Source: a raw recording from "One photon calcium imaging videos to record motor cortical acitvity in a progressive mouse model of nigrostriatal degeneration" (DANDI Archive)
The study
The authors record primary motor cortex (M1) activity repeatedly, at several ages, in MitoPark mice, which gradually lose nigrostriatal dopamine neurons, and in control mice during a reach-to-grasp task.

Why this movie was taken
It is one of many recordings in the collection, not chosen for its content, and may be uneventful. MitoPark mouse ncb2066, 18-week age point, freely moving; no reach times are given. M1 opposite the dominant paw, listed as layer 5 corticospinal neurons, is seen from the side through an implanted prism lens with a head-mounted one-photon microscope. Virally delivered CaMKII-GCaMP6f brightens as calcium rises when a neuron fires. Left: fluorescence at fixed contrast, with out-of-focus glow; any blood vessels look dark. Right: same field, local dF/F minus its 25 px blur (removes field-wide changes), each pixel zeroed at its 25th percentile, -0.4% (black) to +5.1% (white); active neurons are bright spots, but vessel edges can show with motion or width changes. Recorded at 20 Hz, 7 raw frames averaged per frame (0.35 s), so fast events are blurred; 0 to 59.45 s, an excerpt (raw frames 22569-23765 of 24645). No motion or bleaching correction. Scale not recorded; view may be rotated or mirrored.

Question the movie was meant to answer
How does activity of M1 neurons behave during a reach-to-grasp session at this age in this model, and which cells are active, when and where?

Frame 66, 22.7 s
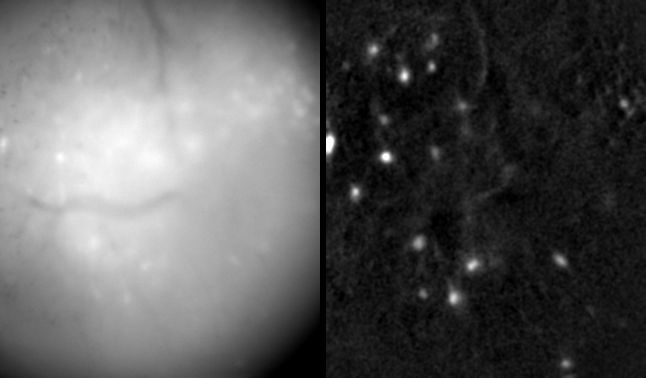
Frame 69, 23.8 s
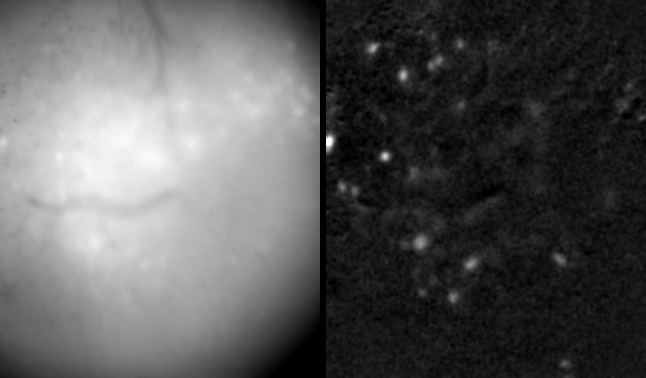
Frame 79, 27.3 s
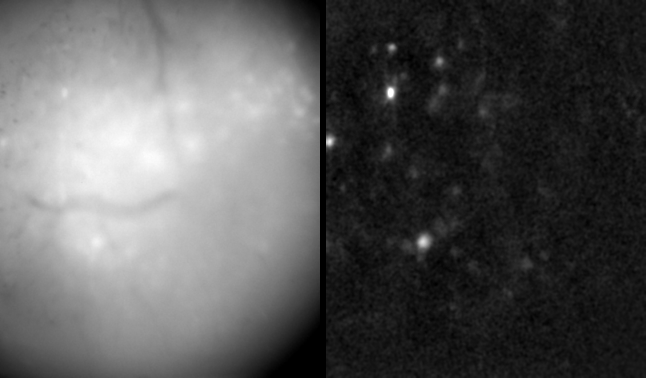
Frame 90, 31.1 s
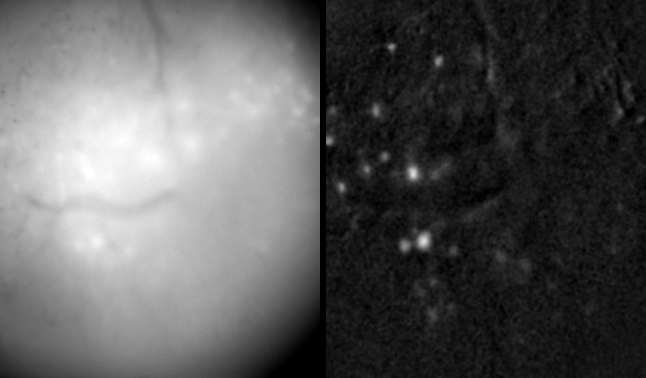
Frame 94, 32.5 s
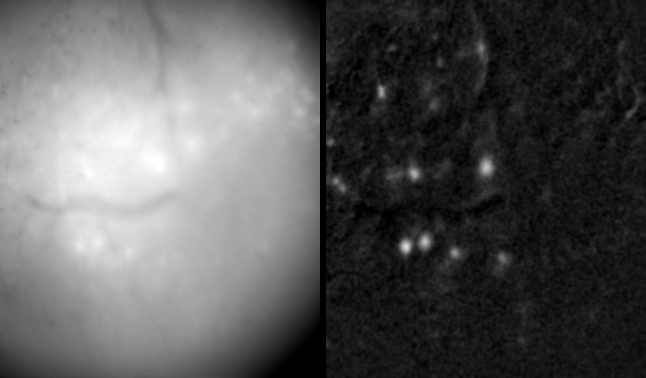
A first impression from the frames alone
A multi-cell activity motif appears to repeat about 31 s apart in a similar order. Seen: the distant deep soma is active at 22.7-23.8 s. By about 24.5-25.2 s a beaded line or chain of spots replaces it, three upper-margin neurons are bright, and the persistent neuron carries its lobe. At 53.5-54.6 s the same deep soma is active again. By 55.3-56.0 s the line returns, what look like the same three upper positions are bright, and the persistent neuron again has its tapered tail. The third row cell and the margin signal also take part both times. The notes recognised the repeated line but not the repeat across the wider group. Inference: M1 may re-enter a stereotyped sequence, perhaps because the mouse repeats a movement, since displacement signs occur in both episodes. Chance overlap among frequently active cells, or a similar tissue shift, could also explain it. The match is not exact: several other members differ.

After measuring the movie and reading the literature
Same motor cortex cells re-fire with similar timing
In one minute of recording from the motor cortex of one mouse with gradual dopamine loss, 19 of 107 detected signal sources switched on in both of two episodes about 31 seconds apart, and 12 of those 19 kept nearly the same timing relative to each other; why they repeated is untested because the behaviour is not in the file.

What could not be tested comes first: behaviour is not in the file, so the cause of this repeat is unknown, and strict rank order across the whole group failed its test.

What is seen is recurrence. At about 22-25 s and again at 53-56 s, an oblique soma far from the others lights first; one and a half to two seconds later a short line of beads and two round cells near the upper margin brighten. In 7 of 8 members measured the positions agree to within about 0.7 px. Of 107 units in the motion-corrected movie, 19 start in both episodes, where 7 to 12 are expected depending on the null. Twelve of those 19 keep a common lag of 30.6 s within one frame, more than reshuffling the same units' times gives (p=0.003), and rare even when every window and lag is searched (p=0.001). Seven of 19 do not keep it. The strictest extraction, with 22 units, no longer reaches significance.

The first reader was wrong on some members: the margin signal is absent the second time, the row cell is weak the first time, and two others were already active before one of the episodes.

The group is not a fixed chain. A late set fires near frames 69, 88, 105 and 157, and 16 of 107 units join at least three of these. The soma also fires without it, and it without the soma. The movie's strongest repeat is in fact another, at a lag of 35 frames.

A repeated action is my best guess, at about 62%. Small tissue jerks precede the four late events, but that test was post hoc and depends on the exact frames, and across all 15 population peaks the link is not significant. Reactivation without movement remains open. A pure motion artefact is unlikely, from shapes and staggered rises, but removing displacement by regression proved an unreliable control: it created repeats in two other movies.

Dopamine loss is not needed. Repeats beyond chance were found in one control and, borderline, in a second, and in none of the three other MitoPark recordings, although an older measure ranks these movies differently. The same mouse at 20 weeks did not show the motif, but only 6 of 16 core cells could be matched.

Frame averaging hides order within 0.35 s. The source paper describes clusters peaking at different times around reaches; temporal patterning in corticospinal and layer 5B cells is known. What is left is a single-mouse description of recurrence with recombination.

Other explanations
1) Internally generated reactivation or a recurring internal state without repeated movement: about 20%. For: changing combinations and lags; weak displacement link. Against: nothing excludes it. 2) Tissue shift or focus artefact: about 6%. For: small steps occur near some onsets. Against: shifts below 0.75 px, somatic shapes, staggered rises and slow decays. Displacement regression is not a clean test: after it 14-15 units still repeat in this movie (null max 10-11; 10 units at lag 88), but it also creates above-null repeats in ncb2769 and ncb2746 and lowers ncb2691 from 24 to 17 (null max 16), so I do not count it as evidence. 3) Chance overlap of frequently active cells: about 5%. For: the strictest extraction loses significance. Against: label swaps keep each unit's rate and event times and still fall short in five of six settings; comparison windows 110-130 and 140-165 are at chance, 11 against 10.5. 4) One bright source counted as several units through one-photon glow: about 4%. For: merging out to 50 px at r>0.5 reduces the shared units to 12. Against: they still exceed chance (p=0.0035). 5) Parkinsonism-related stereotypy: about 3%. Against: repeats were seen in controls and not in the three other MitoPark recordings. Spliced or duplicated frames: excluded.

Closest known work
Nearest opened: PMC13252005 (source paper): same data, functional clusters with different peak times around reaches, averaged over reaches. Left as new: only the description of single-event recurrence with partial recombination in one 60 s excerpt. PMC10175564 (opened, Serradj et al. 2023): corticospinal neurons show a temporal activation pattern, averaged across successful precision pulls, in mice; differs in task and averaging. PMC9620742 (opened, Currie et al. 2022): layer 5B onsets tile the peri-movement window, mostly movement-invariant, with high trial-to-trial variability; differs in being a cued lever task under two-photon imaging. PMC8376248 (abstract only): visual cortex ensembles recurring over weeks or seen in a single session. Peters, Chen and Komiyama 2014 (only as a reference; not opened): reproducible spatiotemporal activity with motor learning.

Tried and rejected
Rejected: a fixed exclusive chain; margin-signal participation; the rank-order claim with rho 0.62, which fails its matched null; displacement regression as an artefact test, because it creates repeats elsewhere; a MitoPark-specific effect. Weak: displacement before population peaks in general (p=0.12). Unmerged-seed recurrence was redone with merged units, where whole-activity similarity only just tops its null (0.275 against 0.271). Cross-session pairwise onset correlation is weakly similar (r=0.154, p<0.0005), but the core late set is not co-active at 20 weeks. Averaging and projection: each frame averages 7 raw frames (0.35 s), so order within 0.35 s cannot be read, and slow calcium decay blurs it further. The side view through one-photon optics can place glow from different depths at one spot. The 25 px blur subtraction and 25th-percentile zeroing affect amplitude but do not give staggered somatic rises; units here came from the left panel with a separate correction. Local-contrast processing was not varied beyond that. The 60 s excerpt, under 5% of the session, limits how often the motif can be counted.

